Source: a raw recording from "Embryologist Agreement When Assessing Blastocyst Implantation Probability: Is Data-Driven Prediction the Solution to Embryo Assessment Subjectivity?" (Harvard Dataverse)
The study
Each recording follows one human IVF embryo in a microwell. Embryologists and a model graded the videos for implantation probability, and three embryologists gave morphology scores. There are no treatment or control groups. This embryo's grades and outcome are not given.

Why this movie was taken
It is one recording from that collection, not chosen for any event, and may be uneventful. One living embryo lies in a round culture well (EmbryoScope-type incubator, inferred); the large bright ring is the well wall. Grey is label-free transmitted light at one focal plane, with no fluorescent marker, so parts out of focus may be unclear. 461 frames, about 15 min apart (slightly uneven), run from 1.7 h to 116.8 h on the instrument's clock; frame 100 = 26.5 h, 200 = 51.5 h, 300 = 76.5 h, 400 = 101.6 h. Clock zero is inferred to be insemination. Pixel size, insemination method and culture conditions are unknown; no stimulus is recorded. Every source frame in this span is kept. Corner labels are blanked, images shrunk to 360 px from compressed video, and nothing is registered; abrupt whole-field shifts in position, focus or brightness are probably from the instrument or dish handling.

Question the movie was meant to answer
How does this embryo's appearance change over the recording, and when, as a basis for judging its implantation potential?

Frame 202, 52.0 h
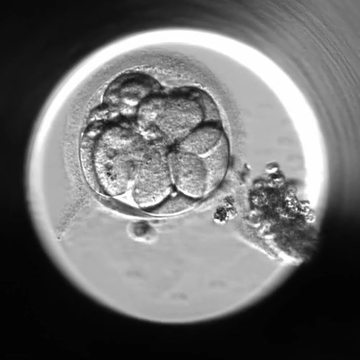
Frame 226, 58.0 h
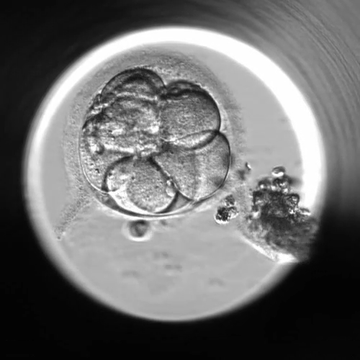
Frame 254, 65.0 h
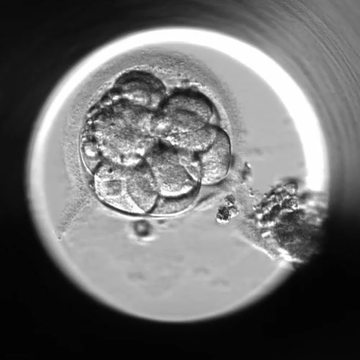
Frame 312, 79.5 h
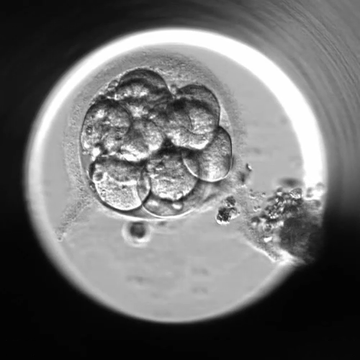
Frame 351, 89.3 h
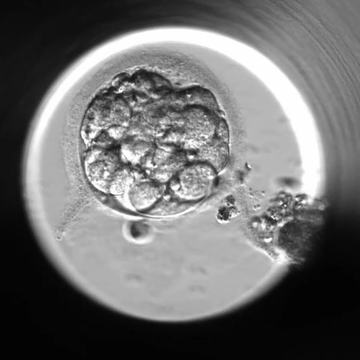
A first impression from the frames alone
A blastomere that seems to lag or stop dividing sits exactly where the excluded group later appears. Seen: from about 47.7 h to 90.3 h one dome-shaped profile with a pale centre stays under the thick coat. It narrows only modestly (by eye about a fifth to a quarter, mostly around 64-65 h) while its neighbours divide repeatedly. By 93.8 h the dome is gone and a smaller, clear, lobed, partitioned group occupies the same place outside the compacted mass. By 103.3 h it is a thin streak against the coat. Established: human morulae can leave cells out of compaction, and such cells may be chromosomally abnormal. Inference: the group could be the remains or late progeny of a slow or arrested blastomere, not only cleavage fragments. The notes left its origin open. Small fragments beside the dome at 83.8-90.3 h are the competing source, and the dome may simply have divided along the optical axis.

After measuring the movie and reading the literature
Left-out cell group probably began as fragments
In this one embryo, a dome-shaped cell that seemed to have stopped dividing very probably divides about a day after it formed, and the clear group later left outside the compacted embryo is more likely to come from small fragments beside that cell, although the link is blurred for about three hours.

The tests that would settle this cannot be run: no nuclei, no DNA, no other focal planes, and the fragments cannot be followed without a break through frames 353-364. What follows concerns one dome and one group in one embryo.

When a human embryo compacts, some material is often left outside. The first reader suspected that here it came from a blastomere that had lagged or stopped, because a dome-shaped cell sat at the same place for two days.

The dome and the later clear group are both real and share the image position. Drift is 0.4 px or less.

The dome is probably not a stopped cell. It appears at about 46 h. The narrowing placed at 64-65 h recovers. The lasting change comes at about 69 h: one wide dome becomes two bulges, and one sinks away. The kymograph breaks there, and the fitted radius falls from 33-37 to 26 px and later to 23. A drop to 26 fits volume halving; the later drift does not show a further division. Another sudden change follows at about 92 h. Neighbouring regions change at about 58, 67-68 and 83 h, so a lag of up to about 11 h against one of them remains possible.

The group has a competing source. Vesicles lie at the dome's left shoulder by 72-83 h, form a chain between dome and coat, and reach the dome's upper left by 89 h. At 93-94 h a clear lobe spreads over the dome while the dome is still visible beneath it. The dome then appears to enter the compacted mass. This is close to the first reader's refuting condition, except for the gap.

Size speaks against a pure fragment origin: outlined area rises from 143 px2 (frame 352) to 623 (frame 380), though 227 to 623 happens after frame 368, in view. Flattened fragments may have been uncovered, or a small late cell added. I give mainly fragments about 60%, a mixed group 25%.

Projection could produce part of this. In one plane, bodies at different depths share a position, rotation can alter a profile's width, and a cell can hide behind the dome. The coat kymograph averages a few pixels of depth, but the key steps were seen in single frames; video compression and shrinking limit detail.

In 0 of 3 other movies did a slow blastomere become an excluded group (2 testable). In EQWJ_737 small bodies flatten against the coat. In ISLI_394 two large excluded blastomeres appear to join later.

The record does not mention this, and the paper was not available. Exclusion of fragments and blastomeres is in print. Nothing general is new; the finding is ordinary.

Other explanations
Origin of the group (with about 60% for mainly fragments):
1) Mixed: fragments plus one small late daughter of the dome, produced around frames 353-361. For: area rise, grainy lobe at 376-380, the 361 episode. Against: no daughter is seen entering the group; much of the area rise is after 368. About 25%.
2) Wholly remains or progeny of the dome (the first reader's inference). For: same place, blurred interval. Against: vesicles already there; dome and lobe side by side at 366-370. About 10%.
3) A body from another depth, brought in by compaction. For: one plane only. Against: a vesicle-sized clear piece is already there at 365. About 5%.
Separate question, the 269 event:
4) Rearrangement or rotation of cells, not division. For: no nuclei followed, whole embryo moves then, radius drifts later too. Against: two bulges, size step, about 23 h after the dome formed. About 20%.
5) Stage or focus artefact: drift is excluded (0.4 px or less); the quiet control box argues against a whole-field jump.

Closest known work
Nearest, PMC8836137 (passages read): review stating that fragments or whole blastomeres are excluded at compaction and that fragments commonly take no part in blastocyst formation. Same end state; it reviews rather than traces one group. What is left as new: only the frame-by-frame history of one embryo, with a gap.
PMC9883889 (passages read): time-lapse classes of partial compaction with excluded or extruded blastomeres, separating large fragments from blastomeres by nucleus or relative size. Figures not seen.
PMC5575028 (passages read): excluded cells followed in some embryos from abnormal cleavage divisions, often with genome loss; 9 of 11 had detectable DNA. Closest to the first reader's inference.
PMC7539487 (passages read): 112 of 175 blastocysts (64%) expelled debris or fragments.
PMC10310642 (abstract read) and PMC8356461 (abstract read): DNA of expelled cells or debris.

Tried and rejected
Automatic rightmost-edge tracking in the kymograph: dominated by neighbouring cells near -70 degrees, discarded. Texture inside fragments versus group: overlapping, uninformative. Narrowing at frame 254 as a division of the dome: recovers by 259. Nuclei in the group: none identified reliably. Frame-difference peaks mark sudden rearrangement and missed changes that the eye sees, so they were used only together with images. Hand outlines are by one reader, and polygon areas have no error estimate.

